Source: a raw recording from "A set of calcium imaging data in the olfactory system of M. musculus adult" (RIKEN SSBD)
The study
In vivo two-photon calcium imaging of the adult mouse olfactory system, at sensory neuron cell bodies, their axon terminals in olfactory bulb glomeruli, and mitral/tufted cells. The collection compares activity during nasal airflow (natural breathing, artificial sniffing or continuous flow) and during odors at several dilutions.

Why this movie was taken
It is one trial (field posterior3, trial 2) of a series with repeats at several airflow rates; here rate 100, probably mL/min. GCaMP (variant not recorded) in olfactory sensory neuron axon terminals reports calcium. Both panels show the same 509 x 509 µm field, 1.99 µm per pixel. Left: fluorescence in gray, lightly smoothed. Right: dF/F against the mean of 0-9 s: black no change, red +12%, yellow +32%, white +60% or more, blue -10%, cyan -20%. 104 frames, 0.429 s apart, 0.0 to 44.2 s of a 45 s recording. Airflow times are not recorded; onset near 13 s is inferred from sampled trials of the series, and the offset is unknown. Limits: 3-frame running mean, spatial blur, no motion or bleaching correction, detector offset not subtracted; too slow to resolve sniffs, so fast flicker or banding may be aliasing.

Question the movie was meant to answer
Does calcium in the sensory axon terminals change during nasal airflow at this rate, and if so where and when?

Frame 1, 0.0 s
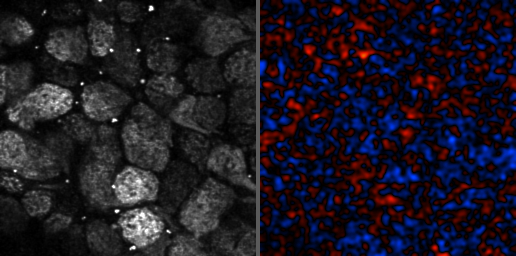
Sensory axons sort themselves into glomeruli on the olfactory bulb surface, and these are the rounded, roughly 50-100 µm territories of grainy GCaMP signal here. From other work, each glomerulus collects axons from neurons expressing one odorant receptor, so each territory probably reports one receptor type. A few tapering strands look like axon bundles entering their glomeruli. The dark seams between them probably hold unlabelled juxtaglomerular cells, while the small intense specks may be autofluorescent material.

Normally, odorants raise cAMP in the cilia of the nasal epithelium, cation and chloride channels depolarise the neuron, and spikes reaching the terminals open voltage-gated calcium channels, triggering glutamate release onto mitral and tufted cells. Many of these neurons also respond to air pressure, apparently through the same cascade, so airflow without added odor could raise terminal calcium in some glomeruli. This trial tests that.

For now the terminals are at baseline: dF/F is a fine patchwork of small rises and falls that follows no glomerular outline, as expected from noise within the reference period. Some glomeruli are already much brighter than their neighbours, but that could reflect GCaMP level, axon density or depth as easily as resting calcium, so it does not show they are more active.

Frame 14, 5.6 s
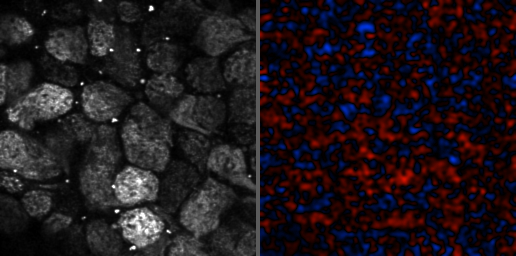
The sensory terminals stay at rest: through 5.6 s no glomerulus raises its calcium and holds it. The small dF/F rises and dips, mostly around 10% or less, change place from one moment to the next. The weak rise now spread across the middle and lower glomeruli runs in loose horizontal bands through several of them and the seams between. Calcium entry driven by one receptor type should instead fill a single glomerulus and stop at its border, so these bands more likely come from slight tissue movement with pulse or breathing, or from aliasing at this slow frame rate. A weak input shared by many glomeruli cannot be excluded.

The glomeruli also keep their positions and relative brightness, so the imaging plane is steady enough for a later response to stand out. The quiet fits little effective airflow drive before the inferred onset, although brief, small transients in single axons would be lost in this noise.

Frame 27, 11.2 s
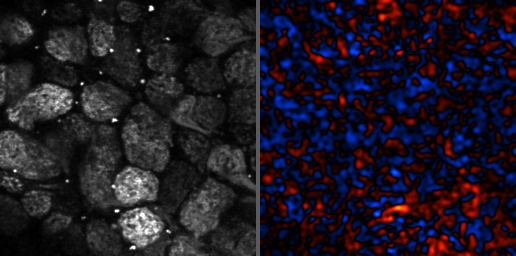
The sensory terminals still show no clear calcium response at 11.2 s, but the tissue has begun to shift very slightly. From about 8.6 s a weak dF/F decrease of 1-2% spreads over the upper and middle glomeruli and the seams alike, which fits a small focus change or bleaching better than many receptor types falling silent together.

Over the same seconds a thin rise strengthens along the upper rim of the brightest glomerulus, with patches of decrease beside it. Airflow-driven calcium entry should fill its terminal field; a rise confined to the edge is what a bright glomerulus nudged upward would give, and the lower half of the field has in fact moved by roughly 0.2 µm that way. So small a shift matters only at sharp bright borders, not for the mean of a whole glomerulus. The patchier rise over the upper part of the large glomerulus to its right is less certain: movement, or weak activity in some of its axons. A small glomerulus at the top edge also rises by about 5% at 11.2 s, too recently to count as a response.

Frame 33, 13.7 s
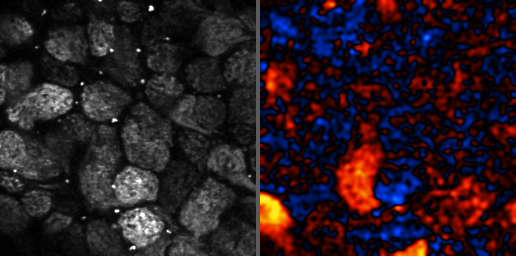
Sensory axon terminals in several glomeruli are now loading with calcium, the first clear response of the trial. The dim glomerulus at the lower left edge leads, rising about 13% at 13.3 s and reaching about 25% by 13.7 s, with its brightest parts nearer 35%. A bottom-edge glomerulus starts almost as early and reaches about 20%. The long dim glomerulus beside the bright round one is barely up at 13.3 s and averages about 11% at 13.7 s, stronger in its main body than in its narrow upper end. A right-edge glomerulus is also at about 11%, and the dim one at the left edge beside the bright elongated glomerulus at about 7%. Filling whole territories while neighbours stay quiet fits receptor-specific spiking and calcium entry, not movement.

The timing matches the inferred airflow onset, so airflow probably drives it, by pressure or by trace odor in the air. The lag between glomeruli may reflect differing sensitivity, though the running mean blurs onsets.

The adjacent bright glomerulus dips by about 4%, perhaps from presynaptic inhibition or lost resting input, though so small a fall could still be focus drift. The large lower-right glomerulus rises by about 6% over more of its area, making weak activity likelier there than before.

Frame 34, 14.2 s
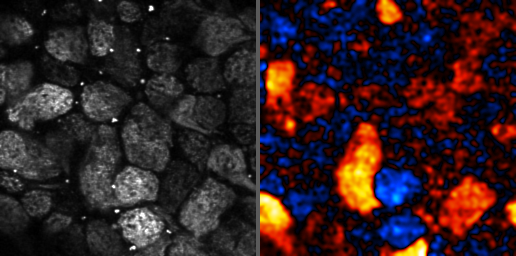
More sensory axon populations are joining the response, and those already active are loading more calcium. The long dim glomerulus climbs from about 11% to 23% within one frame, the left-edge and small top-edge glomeruli strengthen to just over 20%, the right-edge one to about 25%, and the lower-left and bottom-edge ones to about 33% and 39%. The large lower-right glomerulus goes from scattered patches to a filled territory at about 14%, so its axons are now clearly active. This staggered recruitment fits receptor types differing in sensitivity to a shared airflow stimulus, with spiking adding calcium faster than the terminals clear it.

The bright round glomerulus now falls by about 8% across its whole outline, as does the brightest glomerulus below it by about 5%. Because both drops stop near glomerular borders while neighbours rise or stay quiet, focus drift alone now looks less likely. These axons may be losing ongoing spikes, or local interneurons may be inhibiting their terminals through GABA-B or D2 receptors, which in other work limit calcium entry there (PMC8578712); this movie cannot separate the two.

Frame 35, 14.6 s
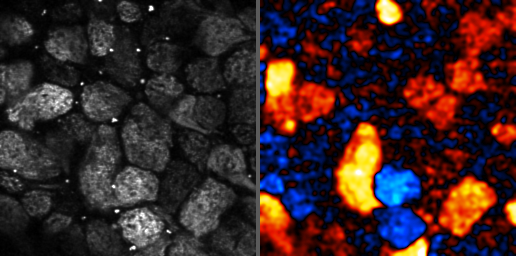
Calcium is still building in most of the responding sensory terminals, and weaker responders now stand out. The long dim glomerulus rises to about 33% on average, with parts above 40%, the left-edge and right-edge ones reach about 38%, the top-edge and bottom-edge ones about 45%, and the large lower-right one about 21%. The bright elongated glomerulus at the left and several in the upper right go from scattered patches to outlined territories near 10-13%, so more receptor types probably share the airflow drive, at lower sensitivity. Dim glomeruli may be changing more than these numbers suggest, because the detector offset in the baseline shrinks their dF/F most.

The lower-left glomerulus, the first to respond, has already fallen from about 33% to 24%. Its neurons may be adapting, or its terminals may be coming under inhibition, but one frame cannot establish a lasting decline.

The bright round glomerulus drops further, to about -13%, and the one below it now falls more evenly within its outline, to about -8%. Deepening while neighbours load calcium fits lost resting spikes or active presynaptic inhibition, and further weakens focus drift as the sole cause.

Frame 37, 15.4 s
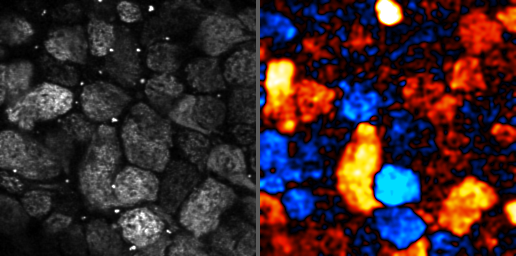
Suppression of the sensory terminals is spreading to more glomeruli, while the excited ones diverge. The bright round glomerulus sinks to about -20%. The one above the long dim glomerulus goes from near baseline to about -8%, and the large left-edge glomerulus, a small one below it and one in the upper left corner also fall, by about 6-10%, within their outlines. A fall this deep, bordering terminals that stay loaded with calcium, makes focus drift an unlikely main cause. Lost spikes and presynaptic inhibition both remain possible, and either implies that these terminals had calcium entering at rest; in other work sensory neurons do fire spontaneously at up to about 10 Hz (PMC13116878). GABA-B inhibition of these terminals is reported to act mostly within a glomerulus (PMC7335155), which slightly favours lost spikes.

The lower-left glomerulus keeps declining to about 11%, confirming its response is transient, probably through adaptation or feedback inhibition, and the bottom-edge one halves from about 45%. The long dim glomerulus peaks at 14.6-15.0 s and has begun to slip, to about 30%, its main body before its narrow upper end. The top-edge one climbs to the scale's 60% ceiling, and the left-edge and right-edge ones to about 40-45%.

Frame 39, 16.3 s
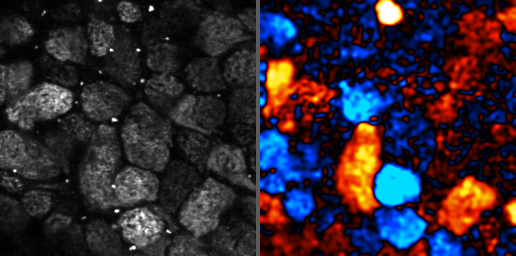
The responding sensory terminals have passed their peak: clearance now outpaces calcium entry in most of them. Between 15.4 and 16.3 s the long dim glomerulus slips from about 30% to 23%, and the left-edge one falls from about 45% to 31%. The right-edge and large lower-right ones ease too, the bottom-edge response drops below 10%, and the weak upper-right responders halve. Adaptation in the cilia or growing feedback inhibition of the terminals could do this. The top-edge glomerulus stays at or above 60%, so its drive persists.

Suppression deepens at the same time. The glomerulus above the long dim one falls from about -8% to -15%, and the brightest and left-edge ones drop to about -12 to -14%. The bright round one sits at the floor of the dF/F scale, but its raw fluorescence is still falling, to the equivalent of about -24%.

The unlabelled seams do not fall with these glomeruli, so a focus change or bleaching can explain little of the drop, which still follows individual outlines.

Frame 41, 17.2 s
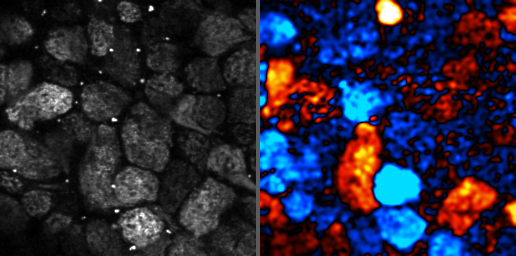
Calcium keeps draining from the excited sensory terminals, while suppression spreads and deepens. Between 16.3 and 17.2 s the long dim glomerulus slips from about 23% to 16%, the left-edge one from about 31% to 22%, and the large lower-right one from about 19% to 13%; the bottom-edge response is now gone. The decline is gradual, as expected if spiking or calcium entry per spike is waning under adaptation or feedback inhibition. The top-edge glomerulus, judged by raw fluorescence, eases from its peak but stays near 60%, and the right-edge one holds about 27%, so their axons are still strongly driven. This makes a complete end to the airflow unlikely.

The glomerulus above the long dim one averages about -16%. Suppression outlasting the excitatory peak fits continued loss of resting spikes, although slow GABA-B inhibition could also persist. Two populations reverse sign: an upper glomerulus goes from about +5% at 15.4 s to -7%, and one at the upper right from +7% to just below baseline, so brief excitation gives way to suppression. The large central glomerulus also drifts to about -4%. In the bright elongated left glomerulus, the rise breaks into strands mixed with dips while the tissue is shifting, so movement probably explains part of that pattern.

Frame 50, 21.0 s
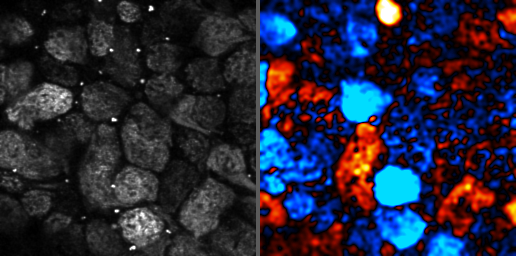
The sensory terminals are settling from the fast onset phase into a slower, sustained pattern, excited and suppressed. The glomerulus above the long dim one reaches about -19% by about 20 s and stays there, and the bright round one levels off near -30% in raw fluorescence, below the dF/F scale's floor. The brightest and large left-edge glomeruli hold near -13 to -15%, and the upper glomerulus that reversed sign sinks to about -10%. Surrounding seams show no matching progressive fall, so bleaching or focus drift explains little of it. Gradual clearance of resting calcium after spikes are lost would fit, as would maintained presynaptic inhibition.

Excitation reaches a plateau. The long dim glomerulus stops falling at about 12-13% from 18.4 s, the right-edge one holds about 22-24%, and the left-edge one settles near 14-16%, so reduced calcium entry nearly balances clearance. The top-edge one stays between 50 and 60%. Such a plateau favours continuing airflow. The large lower-right glomerulus falls to about 7% and loses its rise in the middle while its upper and right parts stay higher. Its axons may be adapting unequally, though slight tissue movement could also produce this pattern.

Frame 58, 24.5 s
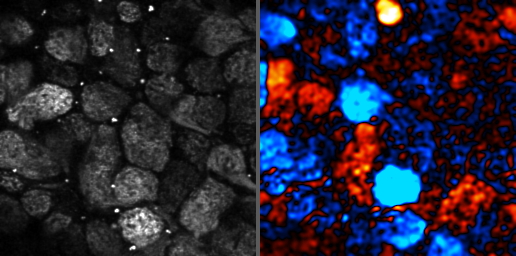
The sensory terminals hold their plateau until about 23 s, and then several excited and suppressed populations turn toward rest together, as they would if the shared airflow drive were weakening. Between 23.2 and 24.5 s the right-edge glomerulus falls from about 22% to 10%, the long dim one from about 14% to 8%, and the top-edge one slips from 57% to about 50%. Over the same second or so the brightest glomerulus recovers from about -14% to -10%, and two small ones at the lower left, beneath the large left-edge glomerulus, rise by about 4-5%. Just before this the left-edge responder had strengthened from about 13% to 21%, so it was not simply adapting.

The glomerulus above the long dim one and the bright round one hardly recover yet, staying near -18% and, by raw fluorescence, -30%. Resting spikes may return later there, or inhibition may wear off more slowly. The lower-left glomerulus instead drops from about 8% to 2%.

The large lower-right glomerulus looks fuller but averages only 7-10%, little changed. Thin paired rises and dips edge several lower glomeruli, where the tissue has moved by about half a micrometre. A shift that small alters borders, not whole territories.

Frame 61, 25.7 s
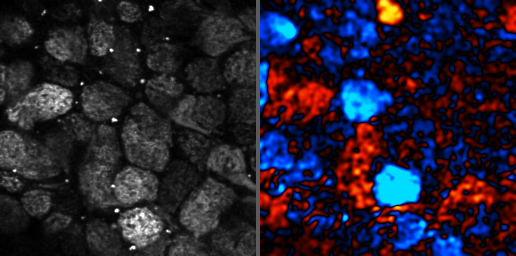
The sensory terminals are now returning toward rest from both directions, much faster than before, so the airflow has probably just ended, at about 24 s. Within 1.2 s calcium in the top-edge glomerulus, the most persistently driven, falls from about 50% to 30%, the left-edge one from about 17% to 5%, and the right-edge one from about 10% to 4%. Meanwhile the brightest glomerulus recovers from about -10% to -4%, the large left-edge one from about -12% to -8%, and two small ones beneath it return to baseline. Even the bright round one begins to lift, in raw fluorescence and in small spots of the dF/F map.

A focus change would not readily make excited terminals fall and suppressed ones rise together; a loss of shared drive would, as clearance lowers calcium and resting spikes resume. The long dim glomerulus holds near 8%, but it had already made its own step down by 24.5 s, so it does not argue against a common offset. Repeat trials at this flow rate turn at the same time, which independent adaptation in each receptor type would not predict. The lower-left glomerulus reverses and starts to rise, from about 2% to 6%.

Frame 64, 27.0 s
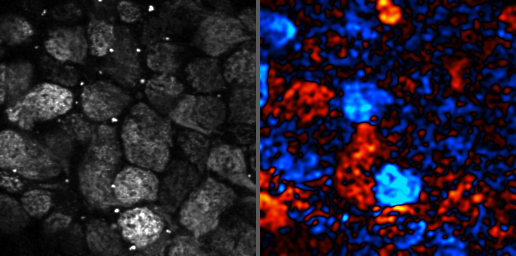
Suppressed sensory terminals are regaining calcium steadily after the common turn near 24 s, while most excited ones drain. The glomerulus above the long dim one recovers from about -15% to -12%. The bright round one lifts off the scale's floor in widening patches, to about -16%, and the brightest one is back at baseline. Two small glomeruli beneath the large left-edge one do not stop at baseline but reach about +4%. Recovery in several separate glomeruli fits resting spikes returning, or presynaptic inhibition wearing off, and the overshoot suggests a brief rebound in firing or in calcium entry per spike.

Among excited terminals, the left-edge responder is nearly at rest, at about 2%, and the top-edge one falls from about 30% to 17%, so clearance far exceeds calcium entry. The long dim glomerulus holds a small residue near 7-8%. The lower-left one climbs from about 6% to 11%. Because it had sunk almost to baseline just before the turn, this is a new rise rather than slow clearance. It starts as the drive falls away, which fits terminals released from an airflow-driven suppression. The large lower-right glomerulus is down to about 3%.

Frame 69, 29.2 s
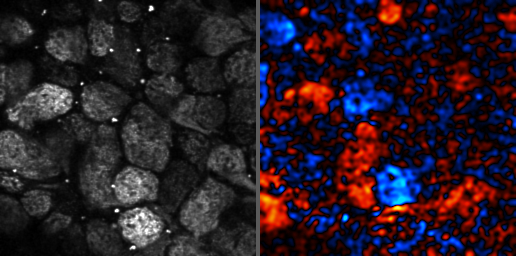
The suppressed sensory terminals keep regaining calcium, now clearly including the bright round glomerulus. It averaged about -16% at 27.0 s, with much of it still at the scale's floor. By 29.2 s only small spots remain there, and the whole averages about -11%. The glomerulus above the long dim one recovers from about -12% to -7%, and the large left-edge one approaches baseline. The unlabelled seams gain less than 1%, so focus explains little of this. Resting spikes are probably returning, or presynaptic inhibition is lifting, at different rates: the brightest glomerulus was back within about 3 s of the turn, whereas the round one is still well below rest. The smallest one beneath the large left-edge glomerulus climbs past baseline to about 10%, a rebound.

The top-edge glomerulus fluctuates around 11-16%, with its steep fall over. The long dim one holds a small residue near 8%, and the lower-left one climbs further, to about 14%, probably still released from suppression. The large lower-right glomerulus regains about 5% in its upper part, and the bright elongated one about 7%. Both have fluctuated alongside movement and are weak evidence of renewed activity.

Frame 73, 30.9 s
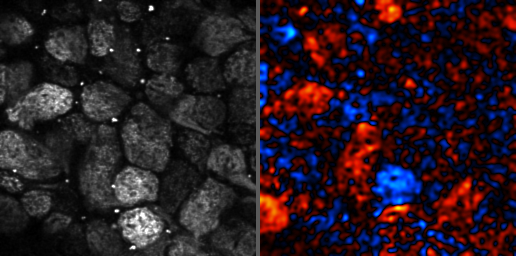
The suppressed sensory terminals continue regaining calcium, each population on its own course. The glomerulus in the upper left corner goes from about -9% to -5%, and the one above the long dim glomerulus to about -3%, while the bright round one recovers more slowly, to about -9%, and still fills its outline. Resting spikes are probably returning, or presynaptic inhibition is fading, at receptor-specific rates. Parts of the quiet tissue at the upper right also turn slightly positive, so a small focus shift may add a percent or two.

Beside the corner glomerulus, a population little involved during the airflow is now up by about 5%, having sat at or slightly below baseline until about 27 s. Its axons may be rebounding after a weak suppression.

Among the other terminals, the lower-left glomerulus holds near 14% and the top-edge one near 15%. The long dim one now loses about half of the rise in its lower end while its upper part stays near 10%. Axons sharing one receptor should decline more evenly, so movement or uneven focus probably contributes, unless the narrow upper end belongs to a separate population. This is weak evidence of further calcium loss.

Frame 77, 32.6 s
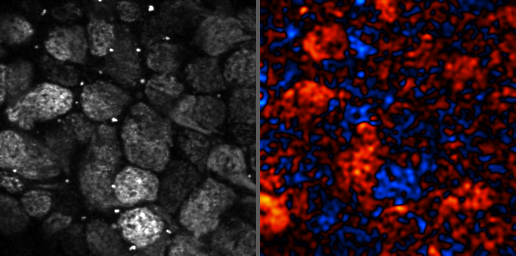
Calcium keeps returning in the bright round glomerulus, the most strongly suppressed set of sensory terminals. Its loss shrinks gradually from about -9% to -5%, while the glomerulus above the long dim one is within about 2% of rest. Resting spikes are probably resuming, or presynaptic inhibition is fading; surrounding tissue rises by only about 1%, so focus alone explains this poorly.

The glomerulus beside the upper-left corner one fills out to its borders at about 7%, its highest value so far, and one at the upper right reaches about 5%. Filling to the borders hints at slightly raised calcium entry, perhaps a rebound after suppression, though a dip beside it leaves movement possible. This is not the left-edge responder of the airflow onset, which is at rest. Top-edge terminals still drain, to about 9%, while the lower-left ones hold near 15%. Their opposite courses fit one fading as its drive is lost and the other released from suppression.

The long dim glomerulus averages about 7%, its lower part having partly refilled, so the dip there at 30.9 s was a brief fluctuation.

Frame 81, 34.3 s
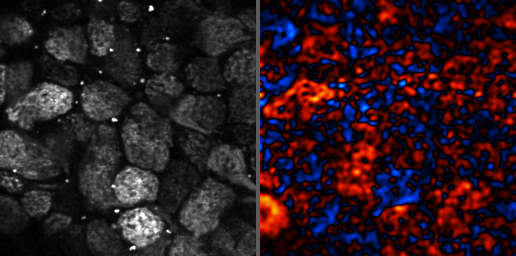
The sensory terminals are mostly in the last part of their recovery. The bright round glomerulus is within about 3% of rest, so its recovery is nearly complete, and the one above the long dim glomerulus is at baseline. The lower-left terminals still hold about 14%, and the long dim glomerulus about 6%. Since the lower-left ones had sunk almost to baseline before they rose, slow clearance cannot explain them; some calcium entry must be sustained there, probably by firing above its earlier resting level. The long dim residue could be either.

The rise in the glomerulus beside the upper-left corner one eases from about 7% to 4%. Horizontal bands cross the upper half of the field at this moment, where the tissue has shifted by almost half a micrometre. Movement therefore probably breaks up its pattern, and a change of a few percent in one glomerulus should not be read as firing stopping.

A dip along the lower border of the bright round glomerulus pairs with a rise on the facing rim of the brightest one, as slight displacement would give. The same may explain the strands in the bright elongated glomerulus and the partial ring of loss, about -4%, in the upper left corner.

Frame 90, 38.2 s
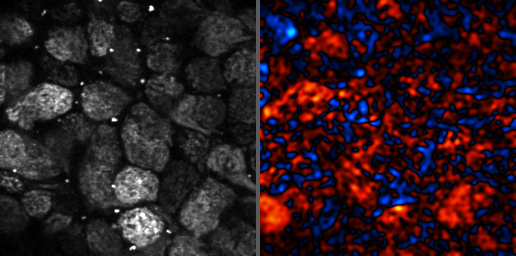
The sensory terminals stay close to rest with a little residual calcium, and the bright round glomerulus has nearly regained its resting level, averaging about -2%. What remains lies mainly along its lower border. There it still pairs with a sharp rise on the facing rim of the brightest glomerulus, in the direction that the small upward shift of the tissue predicts, so it is probably partly displacement rather than missing calcium entry.

The long dim glomerulus keeps only about 5%, in uneven patches. The lower-left one holds steady near 14%, so calcium entry and clearance are balanced there at a level above its starting point. No population changes abruptly, as expected if the airflow stopped well before this interval.

The glomerulus beside the upper-left corner one stays raised by about 4-6% throughout, without a clear second onset. The large lower-right one creeps from about 5% to 7% and fills a little more evenly. Weak spiking or release from suppression could do this. However, the loss of about 6% in the upper left corner persists in the brighter part of its glomerulus, so tissue shift remains a rival explanation for these small changes.

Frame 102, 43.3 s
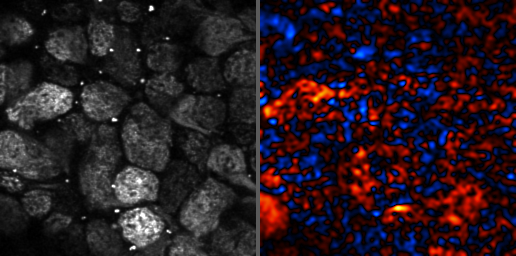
The sensory terminals end close to rest, with residual calcium in only a few populations. The bright round glomerulus has fully recovered, at about +1% from 42.5 s; the slight dip left along its lower border is no larger than the tissue shift would produce. The rim rise on the brightest one, present since before the response, also fits that displacement, though it is larger than a simple sideways shift predicts.

The glomerulus beside the upper-left corner one holds about 4-5% until 42 s and then dips to about 1% at 43.3 s. A dip this brief is no larger than its earlier fluctuations, so it does not show that firing stopped. The large lower-right one stays near 6-7%, patchy but little changed.

The lower-left terminals hold about 10-13%, still well above their level just before the turn near 24 s, so weak sustained calcium entry is likely. The long dim ones keep about 4%, which slow clearance could explain. The bright elongated glomerulus keeps about 7% over much of its outline, but the strongest strands lie along its edge and tip, leaving displacement a serious rival.

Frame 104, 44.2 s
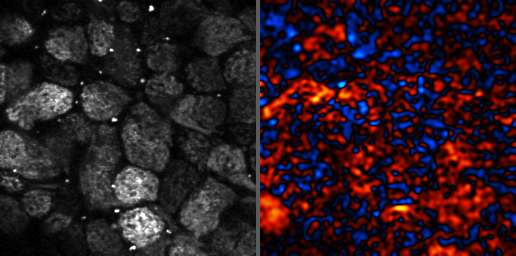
The sensory terminals end the recording near rest, with weak calcium fluctuations rather than a new response. The glomerulus beside the upper-left corner one is back at about 4% by 44.2 s, so the dip at 43.3 s was brief. Its axons may be firing slightly above their starting level, but a dip along the neighbouring border keeps tissue shift possible. The long dim glomerulus is down to scattered patches averaging about 4%, while the lower-left one holds near 13%, too long after its rise for simple clearance. The large lower-right rise, about 6%, spreads past its glomerular outline, as movement or noise would.

Across the trial, terminal calcium did change, selectively and near the inferred onset: some glomeruli rose from about 13 s and mostly peaked within 1-2 s, while others fell and stayed low. From about 24 s the excited ones dropped and the suppressed ones began to recover together, which probably marks the end of the airflow. Airflow probably drove both signs of response, but receptor-level adaptation or lost spiking cannot be separated from presynaptic inhibition here.

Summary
Each glomerulus gathers sensory axons that, from other work, express one odorant receptor, so GCaMP here reports calcium in separate receptor channels. Until about 13 s the terminals stayed at rest. At 13.3-13.7 s the lower-left, bottom-edge and long dim glomeruli loaded calcium, and others joined by 14.6 s. Most peaked by 14-15 s (long dim about 33%, left-edge and right-edge 43-46%), then fell to a lower plateau by about 18 s as clearance outpaced entry. The top-edge glomerulus held near 60% until about 24 s.

Other terminals lost calcium. The bright round glomerulus fell from about 14 s to roughly -30% in raw fluorescence, and the brightest one and the one above the long dim glomerulus followed. Near 24 s both groups turned together: the excited glomeruli dropped within 1-2 s while suppressed ones began to recover, the brightest by 27 s and the round one only by 38-43 s. Lost resting spikes or presynaptic inhibition could explain the suppression. Drift of about half a micrometre shaped rim signals but not whole glomeruli.

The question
Answered for whether, where and when. Terminal calcium changes in selected glomeruli: none holds a rise before 13 s, whereas at 13.7-14.6 s whole territories rise beside others that fall. The rises occur in the long dim, lower-left, left-edge, right-edge, top-edge, bottom-edge and large lower-right glomeruli, more weakly in the upper right. The losses are strongest in the bright round glomerulus, the one above the long dim one and the brightest (15.4-24.5 s). The opposite-sign return at 23.5-25.5 s probably marks the airflow offset, giving about 10-11 s of flow; repeat trials at this rate show the same pattern and the same turn. Because airflow times are not recorded, cause is probable rather than shown. The movie cannot separate pressure from trace odor, resolve sniffs, or by itself show dependence on flow rate.

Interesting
1. Adjacent glomeruli respond in opposite directions: the long dim one rises while the bright round one falls. Airflow may excite some receptor types and silence resting firing in others, or recruit presynaptic inhibition. Sensory neurons fire at rest (PMC13116878), and GABA-B inhibition of their terminals is reported to be mostly within a glomerulus (PMC7335155), which slightly favours lost spikes. I am confident of the opposite signs, not the mechanism. GABA-B and D2 blockers, with imaging of the sensory neuron cell bodies, could separate these.

2. The lower-left glomerulus peaks first (33% at 14.2 s), declines to about 2% by 24.5 s, then rises again to about 14% by 29 s and holds. The late rise begins at the common turn and recurs in repeat trials, so release from an airflow-driven suppression is likelier than renewed drive. In one trial at rate 300 the same glomerulus fell to about -19% during the airflow, as if excitation gives way to suppression as flow grows. Recorded airflow times and graded rates with several repeats would test it.

3. Some terminals overshoot after the turn. A small glomerulus beneath the large left-edge one goes from about -15% to +10% by 29 s, and the neighbour of the upper-left corner glomerulus rises by 5-7% from about 30 s. Both also rise above baseline in repeat trials, so chance fluctuation is unlikely; post-suppression rebound fits, though a repeatable focus shift is not excluded. A calcium-insensitive reference label would help.

